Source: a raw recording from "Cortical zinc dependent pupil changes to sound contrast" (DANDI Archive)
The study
Awake head-fixed mice heard background sounds (dynamic random chords) of equal mean level but low or high contrast, a narrow or wide spread of sound levels, while auditory cortex was imaged and the pupil filmed. It asks whether contrast changes pupil diameter and whether this depends on synaptic zinc, tested with the chelator ZX1, ACSF vehicle and ZnT3 knockout mice.

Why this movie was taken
It is one of many trials, a baseline before any chelator, in a ZnT3 wild-type female, 46 days old. Two-photon imaging of right auditory cortex, 5 frames/s, 33.8 s. Viral GCaMP6f (CaMKII promoter, mainly excitatory neurons) brightens as calcium rises. Left: fluorescence. Right: dF/F against each pixel's 25th percentile, -4.6% (black) to +102.9% (white); field-wide mottling there can be the brain shifting in depth. No sound 0-4 s; low contrast (50-60 dB) 4-14 s; high contrast (40-70 dB) 14-24 s; then no sound. Authors' motion-corrected copy, three-frame smoothing, cropped border; bleaching uncorrected. The eye is not shown; scale not recorded; orientation may be rotated or mirrored. Not chosen for its content, so it may be uneventful.

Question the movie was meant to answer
Does fluorescence in auditory cortex change with sound onset, contrast switch or sound offset, and if so, where and when?

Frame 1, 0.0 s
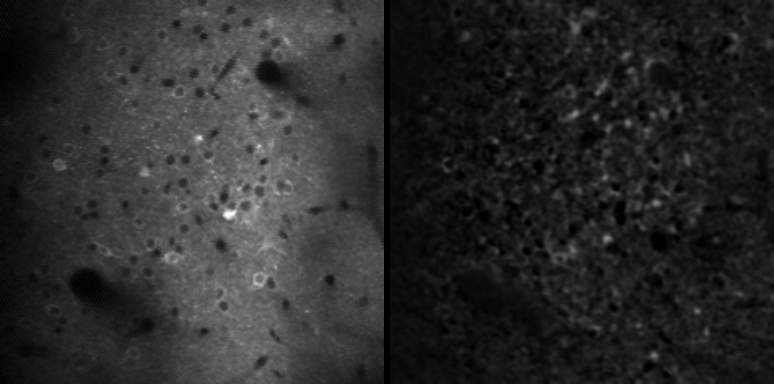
This is a layer of awake auditory cortex in which excitatory neurons sit in a dense felt of dendrites and axons, the neuropil. GCaMP6f reports calcium that enters mainly when these neurons spike or their processes receive strong input. Somata with the sensor kept out of the nucleus appear as rings, and the neuropil supplies the diffuse glow. The many small dark discs are probably nuclei and cell bodies with little or no sensor, while the large dark bodies with smeared shadows are blood vessels. The very bright, compact body near the centre could be an overfilled or unhealthy cell, so its brightness alone does not show activity.

Thalamic and recurrent inputs normally drive these neurons by sound, and their gain is rescaled to contrast. In mouse auditory cortex that rescaling does not depend on parvalbumin interneurons [PMC7191518]. ZnT3 loads zinc into the vesicles of many glutamatergic terminals, and this wild-type mouse should release it normally; in other mice synaptic zinc raised the sound gain of principal neurons [PMC5876454]. The trial asks how the network handles sound onset, then a wider level range at equal mean level.

In the opening silence, many cell bodies look black in dF/F with bright spots and edges beside them. That pairing mainly suggests that the plane now sits at a slightly different depth from the baseline, so little of this texture should be read as firing. Sparse spontaneous activity may lie within it.

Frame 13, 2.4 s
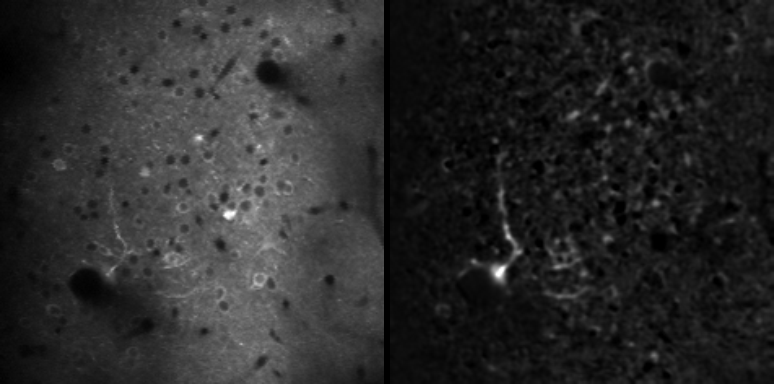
In silence, the network stays sparse, but one neuron now fires a large calcium event. Within 0.4 s, a cell beside the lower large vessel goes from near baseline to strongly raised dF/F: a compact triangular body with a long process leaving one corner and a shorter one leaving another. Short curved segments a little farther from the vessel brighten at the same time, so they may be branches of the same cell crossing this plane. Neighbouring cells and vessel edges hold still, so a depth shift is unlikely. The body is about as wide as the ring-shaped somata, so it is probably a pyramidal soma with its dendrites, although no clear nucleus shows and a thick dendritic branch point remains possible. A burst of spikes spreading back into the dendrites or a local dendritic spike could let this calcium in, and this frame cannot separate them.

Earlier, one soma in the upper field brightened as a ring to about 40% dF/F at 0.8 s and had largely faded by 1.2 s, and another lower down peaked similarly near 2.0 s, fitting brief spontaneous firing. The surrounding neuropil does not rise, so these events are individual, not a population response.

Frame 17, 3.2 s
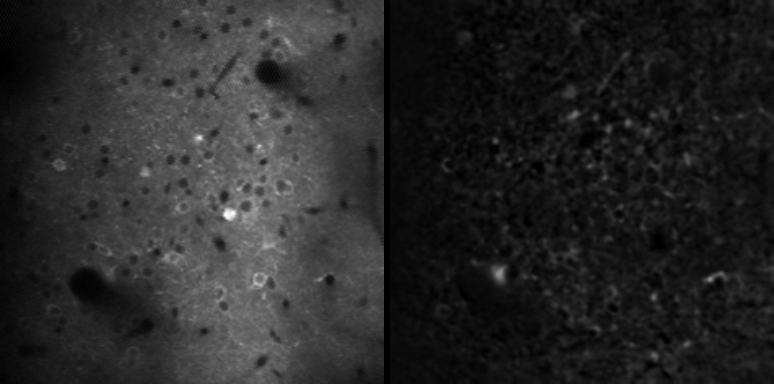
The neuron's calcium is now being cleared, and the thin parts recover first. The long process stays strong through 2.6 s, weakens at 2.8 s and is nearly gone by 3.2 s, while the compact body still holds about half its peak. Thin dendrites have more membrane per volume, so pumps and exchangers probably empty them faster. The body's higher peak, clipped by the display, would also make it outlast them. The curved segments fade along with the process, supporting one shared cell.

A second neuronal process, beside a small dark body across the field, starts rising at 2.6 s, is strong at 2.8-3.0 s, reaching toward the field edge, then dims. It is probably another dendrite firing independently, since most of the tissue between the two stays quiet.

At 3.2 s the plane has probably moved: the pattern of black cell bodies and bright edges present since the start weakens across the field, the central bright cell changes outline and one upper ring looks filled. Some of the latest dimming may therefore be loss of focus, but the fading began earlier. Sound has not started, so both events are spontaneous with respect to the stimulus.

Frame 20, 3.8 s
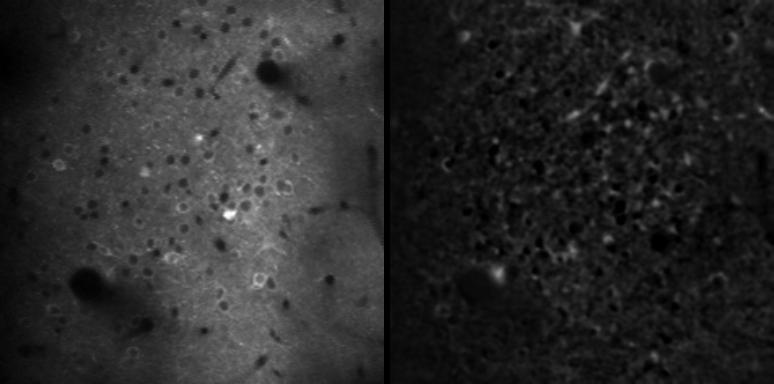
The brain has probably slipped back to its opening depth after the brief excursion near 3.2 s, so most of this texture should not be read as new firing. At 3.6-3.8 s many small cell bodies or nuclei again turn black in dF/F as spots and edges around them brighten, in the same places as during the first seconds. The bright segments along the thin vessel and the one-sided arc beside the large upper vessel return with them. An animal movement could move the plane this way, but we cannot see its behaviour.

Some activity is real. Along the upper field edge the neuropil rises, by about 5% over its 3.2 s level at 3.8 s, and a branched structure there brightens too, so a local group of neurons is probably becoming active just before the sound. Smoothing may carry some of the next frame into this one. A thin beaded process near the side edge stands out at 3.4-3.6 s and is patchier by 3.8 s. It could be an active axon or dendrite, or one passing through focus.

The earlier neuron's compact body stops dimming and holds nearly steady through 3.8 s, perhaps helped by the return of focus, while the second process largely fades. These changes begin before sound onset, so their start is not a sound response.

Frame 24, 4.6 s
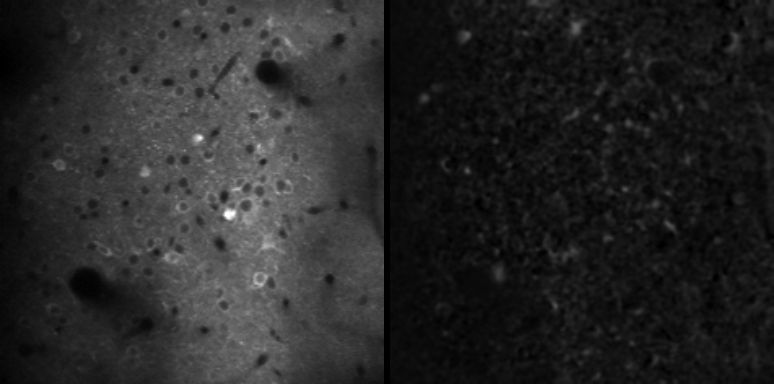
Neurons along the upper field edge show a local network event around sound onset, and it is the clearest population signal so far. Neuropil there reaches about 10% above its 3.2 s level at 4.0-4.2 s and has lost more than half of that rise by 4.6 s, while most of the field rises only about 1% or not at all. A branched structure and a neighbouring patch in this band peak with it, with a small cell nearby. Such a regional glow probably reflects many axons and dendrites active together. It was already climbing before the sound, so low contrast beginning at 4.0 s did not start it. The sound may have added to it, since the steepest rise falls in the first sound frame; one trial cannot separate that from a spontaneous event.

Meanwhile the plane moves. Dark cell bodies and their bright edges fade together by 4.6 s, along with the segments beside the thin vessel, which is again sharply outlined. Field-wide fluorescence falls over the same interval, so no sustained onset response is visible, though the moving plane could hide a weak one.

A small spot near the side edge peaks at 4.4-4.6 s; it could be a neuron or process responding to sound, but one event cannot separate that from spontaneous firing. The earlier neuron keeps clearing its calcium.

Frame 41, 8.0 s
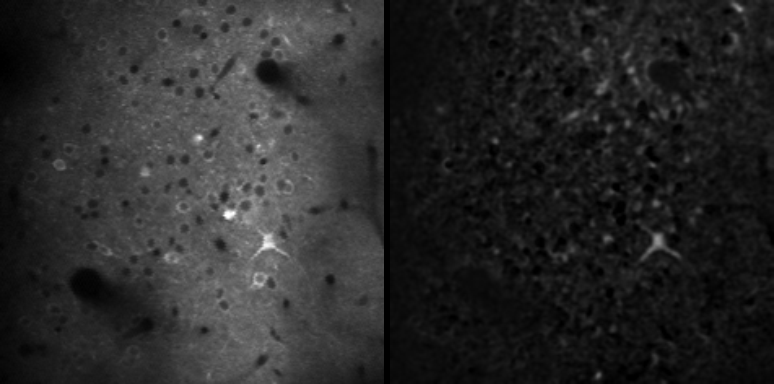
One neuron fires a strong calcium event almost 4 s into the low-contrast sound, as the surrounding network briefly becomes more active. Its branched body, above the bright ring-shaped soma, is slightly below baseline at 6.4-7.2 s, begins to rise at 7.4 s and peaks at 7.8 s with several radiating dendrites lit; by 8.0 s both are already dimming a little. Cell outlines barely change between 7.4 and 8.0 s, so calcium entry explains this better than a depth shift. With no clear nucleus, it may be a dendritic branch point or a grazed soma; a spike burst or a dendritic spike could fill it.

The neuropil over the upper and central field rises sharply between 7.6 and 8.0 s, by about 5% nearest the upper edge and 2% centrally, while the lower field stays flat. The depth texture does not move with it, so this is probably shared synaptic and dendritic activity. A short process at the upper field edge was lit from about 7.0 s and is dimmer at 8.0 s, probably a separate neuron.

The plane partly returns toward its earlier depth: dark nuclei and bright edges are back by 5.8 s and persist. The first neuron has cleared by about 6.4 s, and the candidate sound-responsive spot faded too. The stimulus does not change near 8 s, so neither event is time-locked to sound onset.

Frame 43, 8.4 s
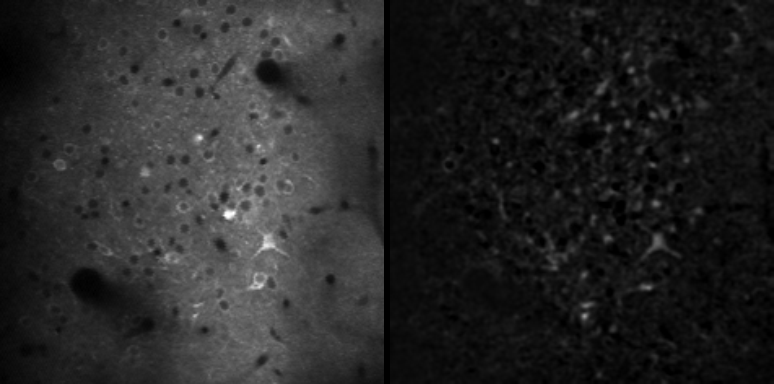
Several processes in the lower half of the field brighten together at 8.4 s, about 4.4 s into steady low contrast, probably through real calcium entry. Through 8.2 s they are faint or absent. Then a pair of short segments between the lower large vessel and the bright ring-shaped soma, a short process against that soma, a small cluster nearer the centre and a thin curved process all rise within about one frame. The soma's neighbour and the paired segments also show in raw fluorescence. The dark cell bodies and bright edges that mark depth stay as they were, so a new plane shift is unlikely. Branches of one neuron weaving through the plane, or coincident spiking in a few neurons, could do this. Whether they decay together should help decide.

The neuropil's rise over the upper field is over within 0.4 s of its peak, so these processes light just as that wider event ends.

The branched neuron is past its peak: its arms fade before its thicker body, as in the first neuron, probably through calcium clearance. No stimulus change occurs here, so nothing links these events to contrast.

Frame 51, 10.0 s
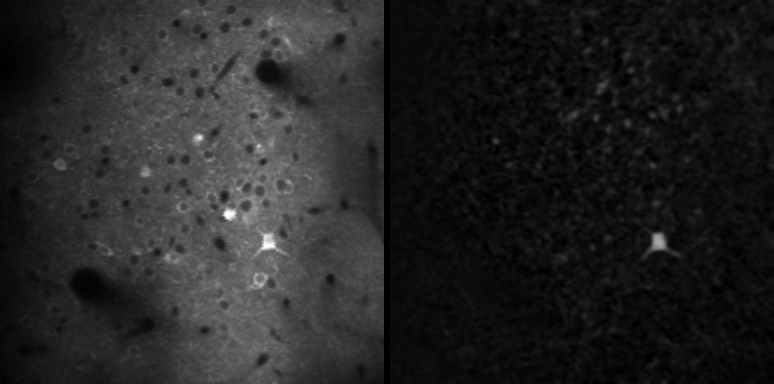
The coordinated event in the lower field runs its course as calcium entry followed by clearance. The processes peak together near 8.6-8.8 s, when a long thin dendrite and a forked cluster that it appears to join light along with the paired segments and the process against the ring-shaped soma. They then dim at different rates: the long dendrite is nearly gone by 9.2 s, while the segments nearer that soma linger to about 9.4 s. Graded decay suits calcium clearance. Their shared timing suggests branches of one neuron weaving through the plane, perhaps an apical tuft, though several co-active cells remain possible.

The branched neuron fires again: after its low near 9.0 s, its body and arms climb through 9.8 s, longer than smoothing alone explains, suggesting repeated spikes. By 10.0 s its arms dim while the body stays bright, repeating the earlier clearance order.

Paired dark nuclei and bright edges subside by 10.0 s as the plane starts to move, which may also contribute to this body's broader outline. Neuropil stays near its level before the 8 s rise, with no population response to the ongoing low contrast.

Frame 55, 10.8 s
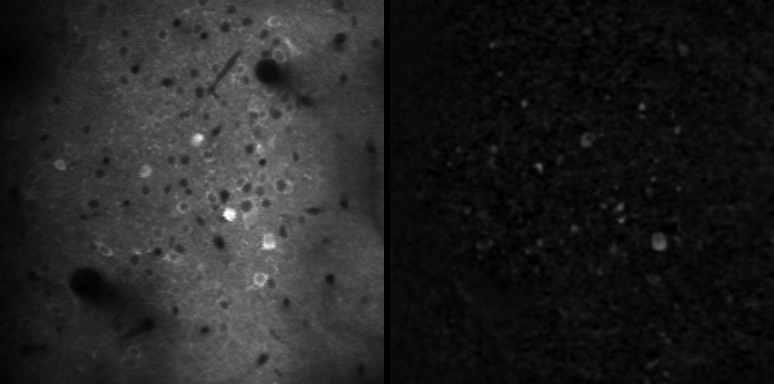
The branched neuron is probably clearing calcium while the imaging plane slips to another level of the same cell. Its arms, still visible at 10.0 s, are almost gone by 10.2 s and absent by 10.4 s, whereas its body dims gradually through 10.8 s. Loss of focus probably contributes to the arms' quick disappearance, so I should not credit clearance alone for their dimming by 10.0 s. The body also rounds up and shows a slightly darker interior, perhaps an emerging nucleus, which makes a soma more likely than the dendritic branch point I considered.

Small spots and a ring around the bright upper cell appear between 10.2 and 10.4 s, then hold nearly constant through 10.8 s while the thin vessel shows a longer stretch of lumen. Such a joint, sustained step fits a new depth better than synchronous firing, although a few spots could be active neurons. The neuropil stays flat under the unchanged low-contrast sound, so there is still no population response.

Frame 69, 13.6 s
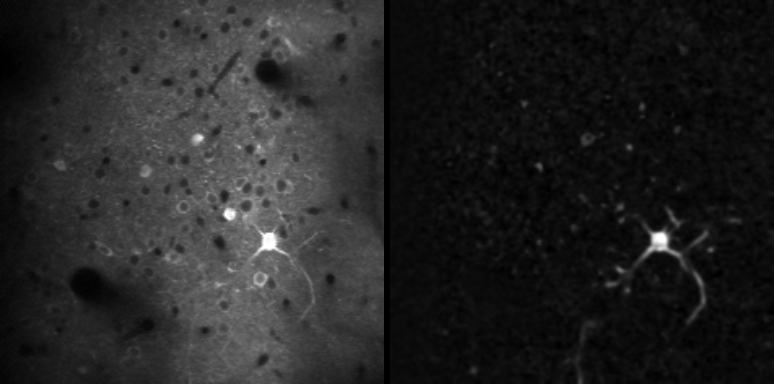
The branched neuron now fires its strongest event so far, probably a burst of spikes whose calcium spreads through its dendritic tree. Its body clears from 10.8 s to near baseline by 12.6 s, leaving a faint rim around a darker centre, which further favours a soma. The body rises alone at 13.2 s, and by 13.6 s it saturates the display while several dendrites light, one curving far from the soma. Back-propagating spikes opening dendritic calcium channels would explain this, although added dendritic spikes are possible.

Small spots and the ring around the upper cell barely change, so the plane is nearly stable. Because the arms reappear at this depth, calcium clearance must explain part of their fading at 10.2 s, although that fading coincided with a real plane shift.

A separate process near the lower edge also brightens, perhaps another branch or a co-active cell. The event precedes the 14 s contrast switch by more than smoothing could blur, so the switch cannot have triggered it, and the neuropil remains flat.

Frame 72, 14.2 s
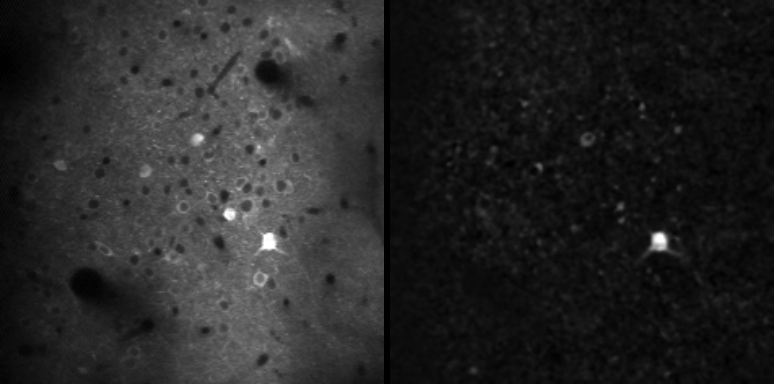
The branched neuron is clearing calcium from its strongest event, and its dendrites empty well before its soma. The arms and the long curved dendrite are only slightly dimmer at 13.8 s, fade sharply by 14.0 s, and by 14.2 s only short stumps next to the soma remain clear. The ring around the upper cell and most small spots persist, so clearance explains this better than loss of focus. The thinner branches' large membrane area probably speeds extrusion. The soma still saturates the display, which hides any early decline there or further spiking.

The process near the lower edge is almost gone by 14.0 s, ahead of the neuron's main dendrites. It could be a thin distal branch or another cell with a briefer event.

High contrast began at 14.0 s. Neuropil is about 1% brighter across the field than at 13.6 s, which gives the tissue faint mottling without a clear depth change. In the lower field that rise began before the switch, while over the upper field most of it comes at 14.0-14.2 s. It is no larger than other fluctuations in this trial, so it may be spontaneous, and 0.2 s is too early to judge a response.

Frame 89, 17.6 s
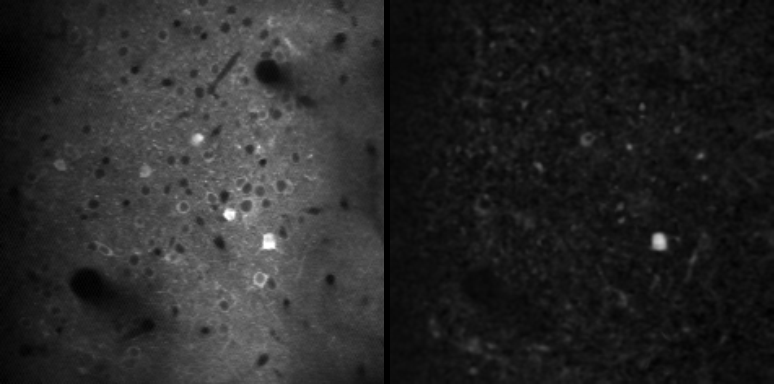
The branched neuron fires again soon after the switch to high contrast. Its nearly empty dendrites partly refill by 14.8 s and are stronger at 15.4 s, when the long curved branch lights again and also shows in raw fluorescence. The arms then fade through 16.4 s and are almost gone by 17.0 s, while the soma starts to dim below saturation at about 17.0 s and is clearly grey by 17.6 s. The ring around the upper cell stays in place, so renewed spiking and clearance explain this better than a depth shift. The wider level range may have helped, but this cell was already bursting before the switch, so one trial cannot link them.

The neuropil stays about 1% up until 14.6 s and is back down by 15.2 s. That is too small and brief to count as a population response to the switch, though a weak one cannot be excluded.

From 17.4 s, a broader network event begins. Neuropil first brightens in an arc beyond the lower large vessel, and by 17.6 s across most of the field, by about 3% over its 17.0 s level, with faint segments beside the neuron and scattered spots. The vessel only looks darker by contrast with the tissue around it. The plane hardly moves, so many axons and dendrites are probably becoming active together, more than 3 s after the switch.

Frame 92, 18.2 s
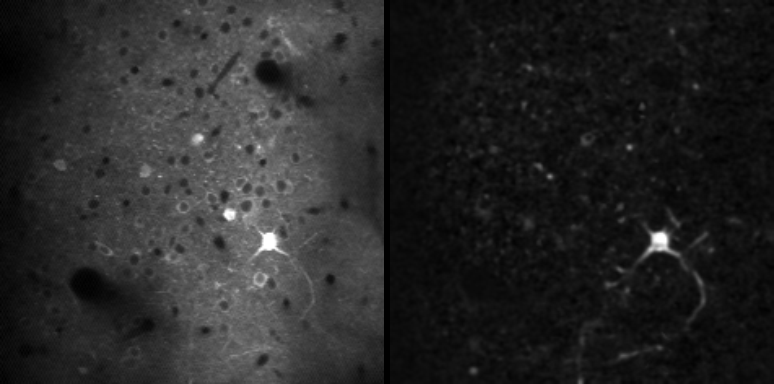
The branched neuron fires another strong burst about 4 s into steady high contrast, on the crest of a field-wide network event. Neuropil across the field peaks at 17.8 s, roughly 4% above its 17.0 s level, and has lost more than half of that by 18.2 s. Its brightest stable somata change less than the neuropil around them and the depth texture barely moves, so shared synaptic and dendritic activity explains it better than a shift. The arc beyond the lower large vessel fades with it. No stimulus transition occurs here, so this is probably spontaneous or driven by the ongoing chords.

Calcium again fills the neuron's dendritic tree. Short stumps return beside the soma at 17.8 s. By 18.0 s the soma saturates and its arms, the long curved branch and a forked branch near the ring-shaped soma are lit, and they remain strong at 18.2 s. The wide, nearly synchronous spread suits back-propagating spikes, but 5 frames/s cannot show where it began. The burst follows the neuropil rise, so common input may have triggered it.

Two processes near the lower edge rise with the arms, one close to where a process joined the 13.6 s burst. This recurrence favours distal branches of the same cell over a co-active neighbour.

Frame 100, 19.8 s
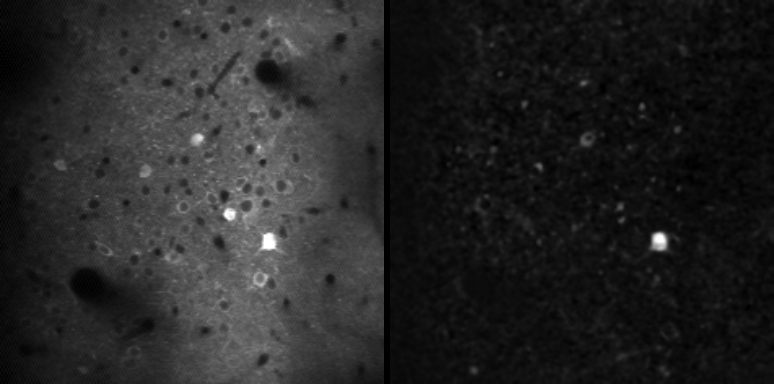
The branched neuron has probably ended its burst, and its calcium is draining inward along the tree from far branches to soma. The long curved branch and forked branch are already weak at 18.4 s and essentially gone by 18.8 s. The thicker stumps next to the soma last until about 19.2 s, and by 19.8 s only the soma clearly glows. The ring around the upper cell and the paired spots near the central bright cell stay visible, so clearance fits better than loss of focus. The quick emptying suggests a shorter burst than the one around 15 s, when the dendrites stayed filled longer. The soma still saturates the display, so some continued firing there cannot be excluded.

The lower-edge processes dim alongside the curved branch, adding support for their belonging to this cell. A small spot below the upper ring also dims by 19.2 s, possibly another process clearing calcium.

Neuropil makes a second, smaller rise of about 1.5% near 18.8 s, then declines through 19.8 s. The dendrites do not refill with it, so the neuron does not follow every network fluctuation. High contrast is unchanged, so this is not a response to a transition.

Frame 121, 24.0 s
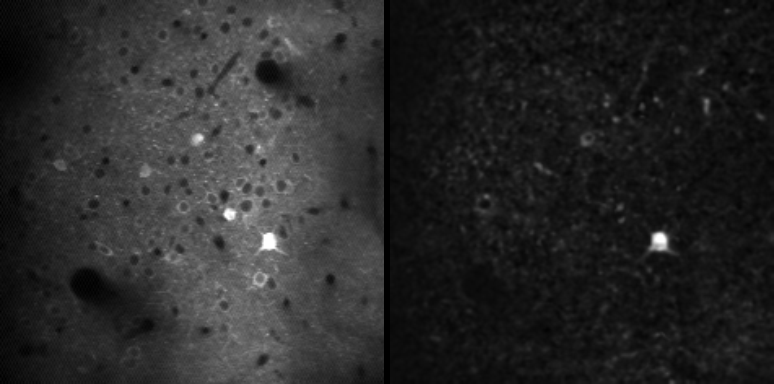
The branched neuron fires again under steady high contrast, but its dendrites fill more slowly and less fully than in the 18 s burst. Short stumps return slightly by 21.2 s, then the arms and curved branch climb together from about 21.8 s to a peak near 22.6 s, at roughly half to two-thirds of the earlier level. By 23.2 s they are weaker, and by 24.0 s only stumps flank the saturated soma. Several spaced spikes probably built up this calcium.

A thin process near the lower edge is visible at 20.4 s while the neuron's arms are empty, rises again near 21.6 s before they fill, and is brightest near 23.4 s as they fade. This weakens my assignment of the lower-edge processes to this cell; at least this one may be a separate axon or dendrite, or a branch with local spikes.

Neuropil begins to rise at about 23.2 s and is nearly 3% up at 24.0 s, strongest in patches near the upper vessel and at the lower edge. Short segments and spots near the upper vessel light by 24.0 s. Depth changes little, so a network event is probably under way. Sound ends only now, so its start is not an offset response.

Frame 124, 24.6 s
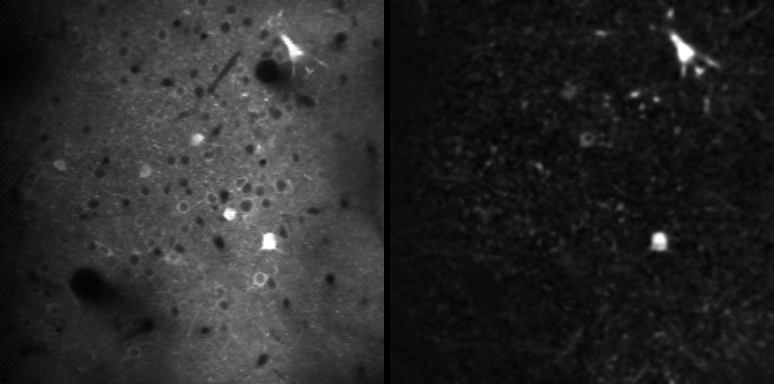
A second neuron, beside the upper large vessel, fires a large calcium event just after the sound stops, making it the best candidate so far for an offset response. Its body is partly raised at 24.2 s, saturated at 24.4 s and brighter along several dendrites by 24.6 s. Smoothing could make the 24.2 s signal precede the true rise, so onset fits offset at 24.0 s. The bright, triangular body with a thick tapering process suggests a pyramidal neuron firing a burst, and nearby tissue stays in place, so a depth shift cannot explain it. Offset responses occur in 30-70% of responsive neurons in mouse auditory cortex [PMC8057817], but one event could be coincidence.

Other processes argue for caution. A small forked piece and a short segment near this neuron were already raised at 24.0 s, before its soma, and two more spots nearby rise with the burst. Neuropil peaks at 24.0-24.2 s and subsides by 24.6 s, having begun rising before the sound ended. The burst therefore rides on a network event that was already under way. A ring-shaped soma nearer the thin vessel peaks near 24.4 s, then dims; it also fired in the opening silence, so its event may be spontaneous. A thin process beside the large vessel was lit before the burst and fades.

The first branched neuron loses its stumps while its soma stays saturated, consistent with clearance.

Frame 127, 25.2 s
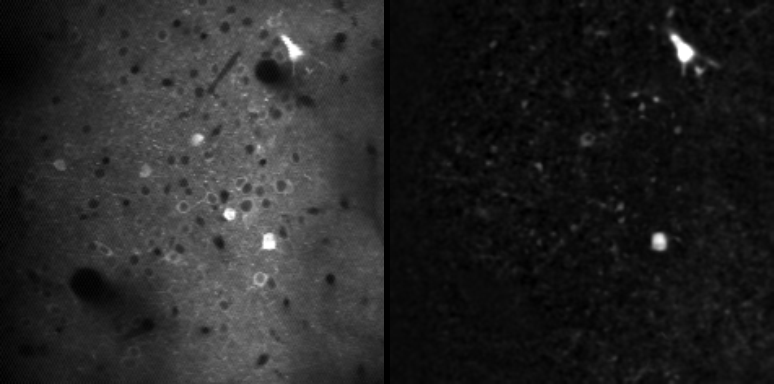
The second neuron is probably clearing calcium after one short burst near sound offset, with no sign of renewed dendritic filling. Its thin dendrites, including the long one running past the large vessel, weaken steadily after 24.8 s and are down to about half by 25.2 s, while the soma and thick tapering process still saturate the display. The same dendrites-first order seen in the first neuron supports real calcium handling. The small forked piece beside the soma lit before it, peaks at 24.8 s and keeps more of its signal than the long dendrite, so it could be a thicker branch or another cell's process. Spots between this neuron and the thin vessel fade over the same interval.

Nearby cells keep their positions and the upper ring persists, so loss of focus explains little of this. The ring-shaped soma near the thin vessel dims to almost nothing, fitting a brief, weak event. The first neuron's soma stays bright with no dendrites refilling.

More than a second after offset, the neuropil has returned to its level before the 24 s rise. A strong population offset response should have appeared by now, leaving this single cell as the clearest candidate.

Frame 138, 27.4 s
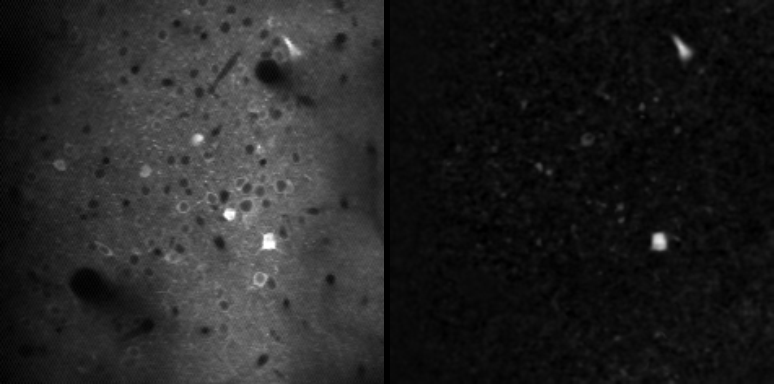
The second neuron finishes clearing the calcium from its burst near sound offset, and nothing suggests it fires strongly again. Its long thin dendrite is nearly gone by about 26.0 s and its short lower dendrite by 26.4 s. The far end of the thick tapering process leaves saturation near 26.0 s, about a second before the soma, which turns grey and shrinks in outline by 27.4 s. Thin parts thus empty first, then the thick process, then the cell body. The soma's small surface relative to its volume, and a large calcium load hidden by display clipping, probably explain its lag. The forked piece beside it remains faintly visible to 26.6 s, outlasting the long dendrite.

The first neuron fires weakly again: its soma, slowly dimming since about 25 s, pauses near 26.0 s and brightens again at 26.6-27.0 s as tiny stumps return, then fades, far less than its earlier bursts. The ring-shaped soma near the thin vessel has a second weak event near 25.8 s, well after offset, which supports spontaneous firing there.

The upper ring stays in place, so the plane is stable. Neuropil drifts slightly downward in silence, with no delayed population offset response.

